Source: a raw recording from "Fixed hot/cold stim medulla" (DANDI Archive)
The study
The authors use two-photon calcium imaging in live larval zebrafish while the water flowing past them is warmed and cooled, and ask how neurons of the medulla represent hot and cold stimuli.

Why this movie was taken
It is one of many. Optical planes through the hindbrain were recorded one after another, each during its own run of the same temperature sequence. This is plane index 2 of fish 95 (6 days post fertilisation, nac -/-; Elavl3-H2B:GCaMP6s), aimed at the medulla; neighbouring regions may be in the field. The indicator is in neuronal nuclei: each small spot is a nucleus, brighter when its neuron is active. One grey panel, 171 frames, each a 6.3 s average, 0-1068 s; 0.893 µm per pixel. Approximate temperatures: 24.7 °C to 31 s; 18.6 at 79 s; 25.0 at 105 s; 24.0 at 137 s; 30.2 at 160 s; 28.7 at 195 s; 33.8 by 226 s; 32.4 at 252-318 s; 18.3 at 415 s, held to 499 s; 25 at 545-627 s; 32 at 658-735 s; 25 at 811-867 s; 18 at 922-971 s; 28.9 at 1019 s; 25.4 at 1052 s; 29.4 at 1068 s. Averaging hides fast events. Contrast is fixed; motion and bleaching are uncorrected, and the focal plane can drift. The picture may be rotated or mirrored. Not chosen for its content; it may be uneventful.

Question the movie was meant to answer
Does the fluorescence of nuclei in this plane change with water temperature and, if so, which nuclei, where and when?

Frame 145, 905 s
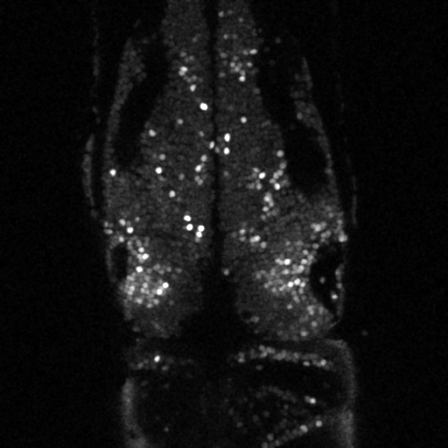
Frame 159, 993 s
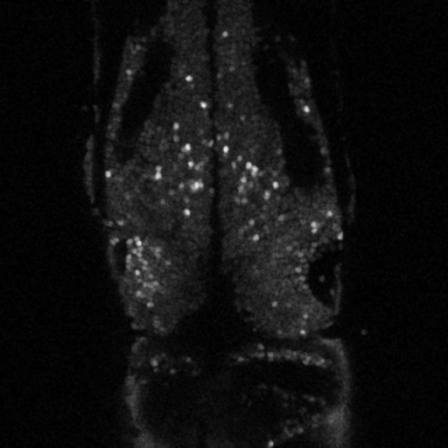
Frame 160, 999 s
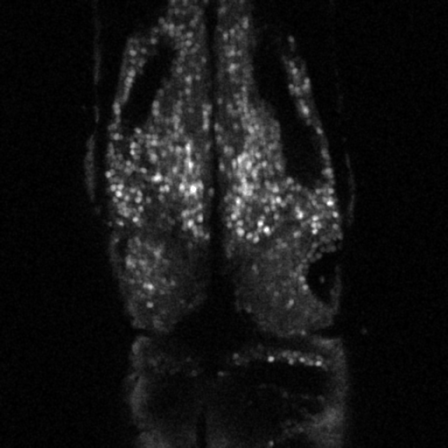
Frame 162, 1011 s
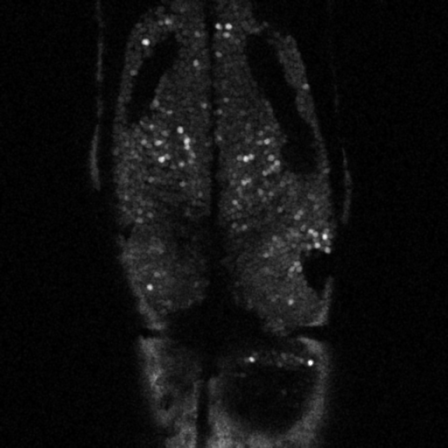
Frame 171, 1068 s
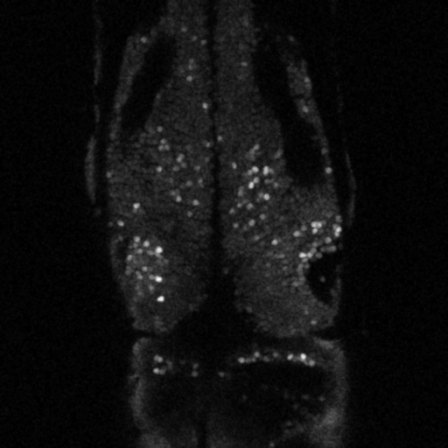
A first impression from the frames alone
Medulla-wide volley during fast warming out of the cold. Seen: within one 6.3 s average, bright medullary nuclei rise from about 60 to about 210 on both sides. They stay active at 1005 s and mostly clear by 1011 s. Water was only about 26-27 °C, but this is the fastest warming of the sequence, straight out of 18 °C. The earlier notes report a burst in the same 6 s in other planes and a second fish, but not in a third fish warmed more slowly. Inference: the network may be triggered by warming rate, or by rebound when cold drive is withdrawn, rather than by absolute heat. The slower rewarming at 499-545 s in this plane evoked no such burst. A pump or valve event, or another event at that time, remains possible. The background mentions only temperature tuning, not an all-network event.

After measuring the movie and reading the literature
Fast warming triggers a movement-like medulla-wide burst
In two of three larval fish, the quickest warming out of cold water made over a hundred hindbrain cells light up together for about 12 seconds, but largely the same cells also fired once at about 25 °C in one of those fish, so the burst probably marks a vigorous movement (not recorded here) and not a dedicated warming signal.

What could not be tested comes first: there is no tail record and no valve log, so the cause of this event is inferred.

At about 999-1005 s, on the fastest warming of the run, much of the medulla lights up on both sides and is dark again two frames later. Bright nuclei go from 50 to 136 and 137, then 35. The gain ends at a sharp rostral edge, and a 0.7 px shift cannot explain it.

It is locked to the protocol. Five full-sized volleys occur in six recordings. Three are at frame 160: fish 95 planes 0 and 2, and fish 85. Plane 5 has a smaller rise and plane 14 a weak one there; fish 73, warmed more slowly, has none. Time-shuffled recordings never align as well in 5,000 trials. That is two of three fish, and it cannot separate warming rate from cold history or a valve step. Release from cold alone is not enough: earlier rewarming from about 18.5 °C at 0.24-0.25 °C/s gave no volley in planes 0, 2 or fish 85.

Two of the five volleys count against a warming-rate signal. In the main movie one fires at 622-628 s, near a steady 25 °C, although its frame ends about 1 s after the listed ramp onset. In fish 73 one fires at 1062 s on a 0.13 °C/s ramp. The 622 s volley uses largely the same cells: 143 of 193 picked nuclei rise in both, amplitudes correlate at 0.55, and high-pass maps at 0.63 against at most 0.05 for displaced controls. The following frames agree less (106 of 223 nuclei; map r = 0.28, amplitude r = 0.06), perhaps from depth movement.

The five full volleys rank 1 to 7 of 171 for blur of the caudal tissue, which random frames did not match in 20,000 trials. The two smaller ones rank 39 and 146. Similar blur occurs without a volley on other ramps, and blur follows activity only weakly over a run. Blur shows tissue movement; that the fish swam or struggled is my inference.

The nearest paper opened, PMC10310322, places behaviour neurons and a heating-rate type in hindbrain. PMC12151342 links swim generation to the temperature derivative, and PMC10545542 shows medullary neurons active in locomotion. What is left as new is the shared timing during rewarming. No source paper was found.

A movement made likely by fast warming is the best account, about 65 %. A movement-free sensory volley (15 %) or a flow jolt (13 %) remains. Averaging of 15 raw frames blurs nuclei and hides firing order, but would not make a gain limited to the medulla. Tail video and the valve log, aligned to frame 160 in all planes, would decide.

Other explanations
1. Sensory volley to warming rate or cold rebound, without movement, about 15 %. For: the four fish 95 and fish 85 recordings other than the weak plane 14 have ramps of 0.30-0.40 °C/s there, against 0.27 or less for their other ramps (at most 4.8 % rising px; 4.4-18.8 % at frame 160, so plane 5 overlaps this range); it follows 50 s at 18 °C. Against: 2 of 5 full volleys off a fast ramp; no volley at 79-105 s (18.5 to 25 °C, 0.24-0.25 °C/s) in planes 0, 2 and fish 85, so release from cold alone is not enough. The two cold holds differ in length, so rate, history and end temperature are not separated.
2. Valve, flow or mechanical jolt, about 13 %. For: fixed protocol time; frame 100 ends within about 1 s of the listed 627 s ramp onset. Against: no volley at frames 100-101 in the other 5 recordings; fish 73 fires at another time. No valve or pump log exists, so this is untested.
3. Focus shift, averaging or registration artefact, about 3 %. Tissue does move with temperature, but the gain stops at the rostral edge and fades within two frames.
Remainder: other spontaneous network states.

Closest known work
Nearest: PMC10310322 (opened, passages only). Same: larval zebrafish, heat stimulus; behaviour neurons enriched in hindbrain; a hindbrain cluster computing heating rate; a cold-excited type in hind- and midbrain. Different: the passages read show no medulla-wide volley on a fast ramp out of cold.
PMC12151342 (opened, passages). Same: swim generation depends on the temperature derivative. Different: behaviour and models, no such volley.
PMC10545542 (opened, passages). Same: medullary V2a neurons active during locomotion of larvae. Different: spontaneous or electrically evoked, no temperature.
Left as new: only the timing, i.e. a medulla-wide event at the same protocol moment in 2 of 3 fish, during rewarming from cold.

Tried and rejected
Corrected from my first report: (a) "every other ramp at most 4.8 % rising pixels" was wrong across all movies; fish 73 reaches 10.3 % on a 0.13 °C/s ramp. (b) The 622 s frame was called steady 25 °C without limits; it extends to about 628 s, up to about 1 s past the listed ramp onset. (c) My displaced control had used different frames; it was rerun on 100 v 160.
Rejected: displacement alone (0.7 px); resting anatomy as the source of the map match (r stays 0.63); cold release alone.
Control that worked: blurring frame 161 vertically by 3-4 px lowers its sharpness ratio from 1.00 to 0.82-0.70, the range of frames 100 and 160 (0.67, 0.70).
Processing: each frame averages 15 raw frames, with 0.8 px smoothing and no motion correction. Averaging can smear nuclei and hides order of firing; it cannot create a gain confined to the medulla. Smear could merge or lose nuclei, so counts at frames 100 and 160 are approximate. Single planes are shown, so movement in depth could swap some cells, a possible reason for the poorer 101 v 161 match. Fixed contrast excludes display rescaling within a movie, but pixel thresholds are not comparable between movies.

